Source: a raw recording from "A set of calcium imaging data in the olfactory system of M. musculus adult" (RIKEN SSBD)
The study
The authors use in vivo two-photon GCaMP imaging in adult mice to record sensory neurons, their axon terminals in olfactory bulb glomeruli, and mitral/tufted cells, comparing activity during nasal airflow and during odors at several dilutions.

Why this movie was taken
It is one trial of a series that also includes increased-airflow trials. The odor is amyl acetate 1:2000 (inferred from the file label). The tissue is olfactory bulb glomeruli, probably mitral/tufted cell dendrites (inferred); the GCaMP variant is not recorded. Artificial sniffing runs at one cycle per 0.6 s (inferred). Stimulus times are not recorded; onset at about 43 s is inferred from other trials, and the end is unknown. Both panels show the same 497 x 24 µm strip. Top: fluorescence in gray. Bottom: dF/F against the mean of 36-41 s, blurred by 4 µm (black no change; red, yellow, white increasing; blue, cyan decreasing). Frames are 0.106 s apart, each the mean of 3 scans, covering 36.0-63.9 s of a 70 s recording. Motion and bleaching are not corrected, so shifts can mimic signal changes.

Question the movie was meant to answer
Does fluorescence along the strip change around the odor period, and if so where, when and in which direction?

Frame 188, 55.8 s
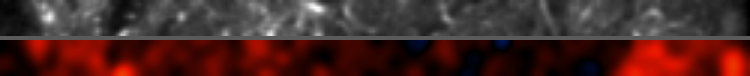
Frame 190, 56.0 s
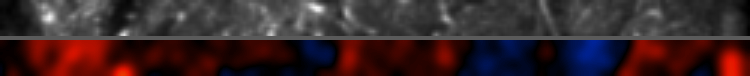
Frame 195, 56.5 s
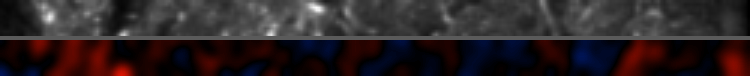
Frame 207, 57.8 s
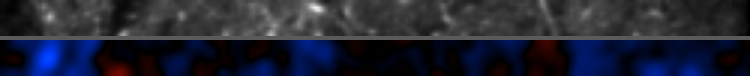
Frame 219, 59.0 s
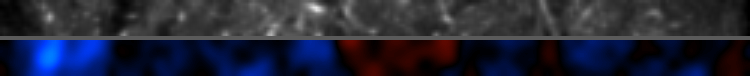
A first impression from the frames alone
The rhythm loss comes about 1–3 s after the odor ends, not during the odor. Seen: the leading glomerulus collapses between 55.1 and 56.0 s, but the far one still pulses to about 20–27% near 56.1 s and is clearly positive again at 56.7 s. It drops below baseline near 57.1 s, and its gap side misses an upswing at 58.6 s. It also kept pulsing through the whole odor. Inference: simple adaptation should be strongest when the odor ends and then recover, yet responsiveness worsens after the inferred end. That timing suits a slow process, such as delayed inhibition or a calcium-activated afterhyperpolarization. It also suits lingering odor that kept adapted receptors near threshold until it cleared.

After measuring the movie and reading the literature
One glomerulus pulses early, then nearly stops
In one trial, one cluster of nerve endings in a mouse's smell center kept pulsing for about two seconds after a smell seemed to end, earlier in each sniff than before the smell, and then dimmed below its starting level and barely followed the sniffs for at least five seconds.

What cannot be tested comes first: there is no valve, airflow or odor-concentration trace and no second odor trial. Everything below is one glomerulus in one odor trial of one, and its cause is untested.

The far glomerulus normally brightens with each 0.6 s sniff. Its rhythm is 21.4% before odor, 18.2% during it, 18.0% just after the inferred end and 3.6% later. The reader was right about the delay: the leading glomerulus stops pulsing at about 55.4 s, while the far one loses half its rhythm and half its mean at about 57.5 s. All 12 tiles of the far glomerulus agree, against none of 12 for the early phase or the strong rhythm loss in the airflow trial.

The reader missed the timing of the pulses. Against a region that keeps following the sniffs, far peaks move from 0.066 s late to 0.106 s early in odor. My first measure made the tail look wholly odor-timed, but its windows reached back into the odor. Windows wholly after 55.4 s give an intermediate phase, 0.10-0.13 s earlier than rest, with a resting component of 0.16-0.33. Injected signals show that neither an intact resting rhythm nor simple decay would look like this.

So continued odor drive that fades and uncovers a depressed resting response is my preferred reading, at about 45%. A slow inhibitory or intrinsic process stays plausible at about 30%, because a partial resting response in the tail could be what worsens. The argument against adaptation is not secure, since odor can hide weak airflow responses until it clears.

Several measurements go against a simple story. Late odor arrival does not predict late offset: mid2 starts late and ends early, while edge, spot and mid1 start early and end late. Slow offsets occur without odor, in the leading and edge regions of the airflow trial. The leading glomerulus responds more strongly to odor yet keeps its resting rhythm, 9.9 to 10.6%, and has its clearer after-drop following airflow. The far rhythm is the only one of seven to fall below half; mid1 and spot fall to just over half.

Could processing make it? The supplied movie is compressed, gamma-coded, smoothed and averaged over three scans, about 5.7 frames per sniff. This blurs absolute timing and size but acts alike across the strip and in both movies. Motion, saturation and offset do not explain it. The excerpt ends at 63.9 s, so recovery is unknown.

The likely source paper could not be opened. Suppression after odor is known; only the sniff-by-sniff course here is left as new. Repeated trials with measured odor would decide: lingering odor predicts a tail that lengthens with concentration.

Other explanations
1. Slow circuit or cell process after odor (delayed inhibition, afterhyperpolarization, odor afterresponse), about 30%. For: mean below rest and rhythm 3.6% through 63.8 s; selective to one glomerulus; a partial resting component of 0.16-0.33 in the tail could be a resting response that then worsens. Against: that component was -0.20 in odor and never near 1, so a full resting response is not seen before the loss.
2. Adaptation during odor without lingering odor, about 12%. For: the far odor mean falls from about 110% to 27%; an after-drop also follows airflow. Against: no source for the early-phase tail; the strongly driven leading glomerulus keeps its rhythm.
3. Odor really ended near 57 s, about 10%. For: no valve trace. Against: leading rhythm stops at 55.36 s; mid3 and mid4 rhythm steps up at 55.2-55.4 s in both trials.
4. Motion, bleaching, saturation, indicator decay or fitting, about 3%. Against: checks.

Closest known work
Nearest opened: PMC13066794 (passages read). Mouse bulb and locust activity after odor is anticorrelated with the odor response, including suppression of glomeruli after odor offset, long-lasting. Same: an excited glomerulus goes below baseline after odor. What is left as new: the sniff-by-sniff course, an early-phase rhythm fading over about 2-3 s and a near-absent airflow rhythm afterwards, in 1 glomerulus.
Others opened (passages):
- PMC8059884: glutamate input includes prolonged increases returning slowly after odor; suppression usually follows reduced input. Differs: no airflow-rhythm comparison seen.
- PMC13116878: basal glomerular activity depends on airflow. Differs: slow maps, no sniff cycles at odor offset.
- PMC5719977: mitral cells adapt to long odor, about 50% of peak at 15 s. Differs: background odor.
- PMC8474650: mitral/tufted adaptation to repeated odor. Differs: no post-odor airflow rhythm.
- PMC3610170: sniff-driven transients and habituation. Differs: no late loss.
- PMC3027679: flow rate alters bulb odor responses in rat. Differs: no offset.
Not opened: Iwata 2017 (not found).

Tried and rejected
REJECTED: motion; saturation and offset; general loss of sniffing or focus (mid3 rhythm kept); phase shift made by the fit on a falling mean (injected resting rhythm returns with a shift of at most 0.006 s); passive decay of an odor rhythm cut at 55.4 s (at most 2.4%).
WITHDRAWN: tail lag -0.090 s and resting component -0.07 (windows crossed 55.4 s; a check replaces); 'late arrival and late clearance explain both ends'; any general rule that depression is stronger after odor than after airflow. In the leading glomerulus it is the reverse: rhythm 9.9 to 10.6% and mean about -5 to -9% after odor, against 9.5 to 6.9% and about -27% after airflow.
NOT RELIED ON: the two-vector split, which assumes additivity. A check was a script error.

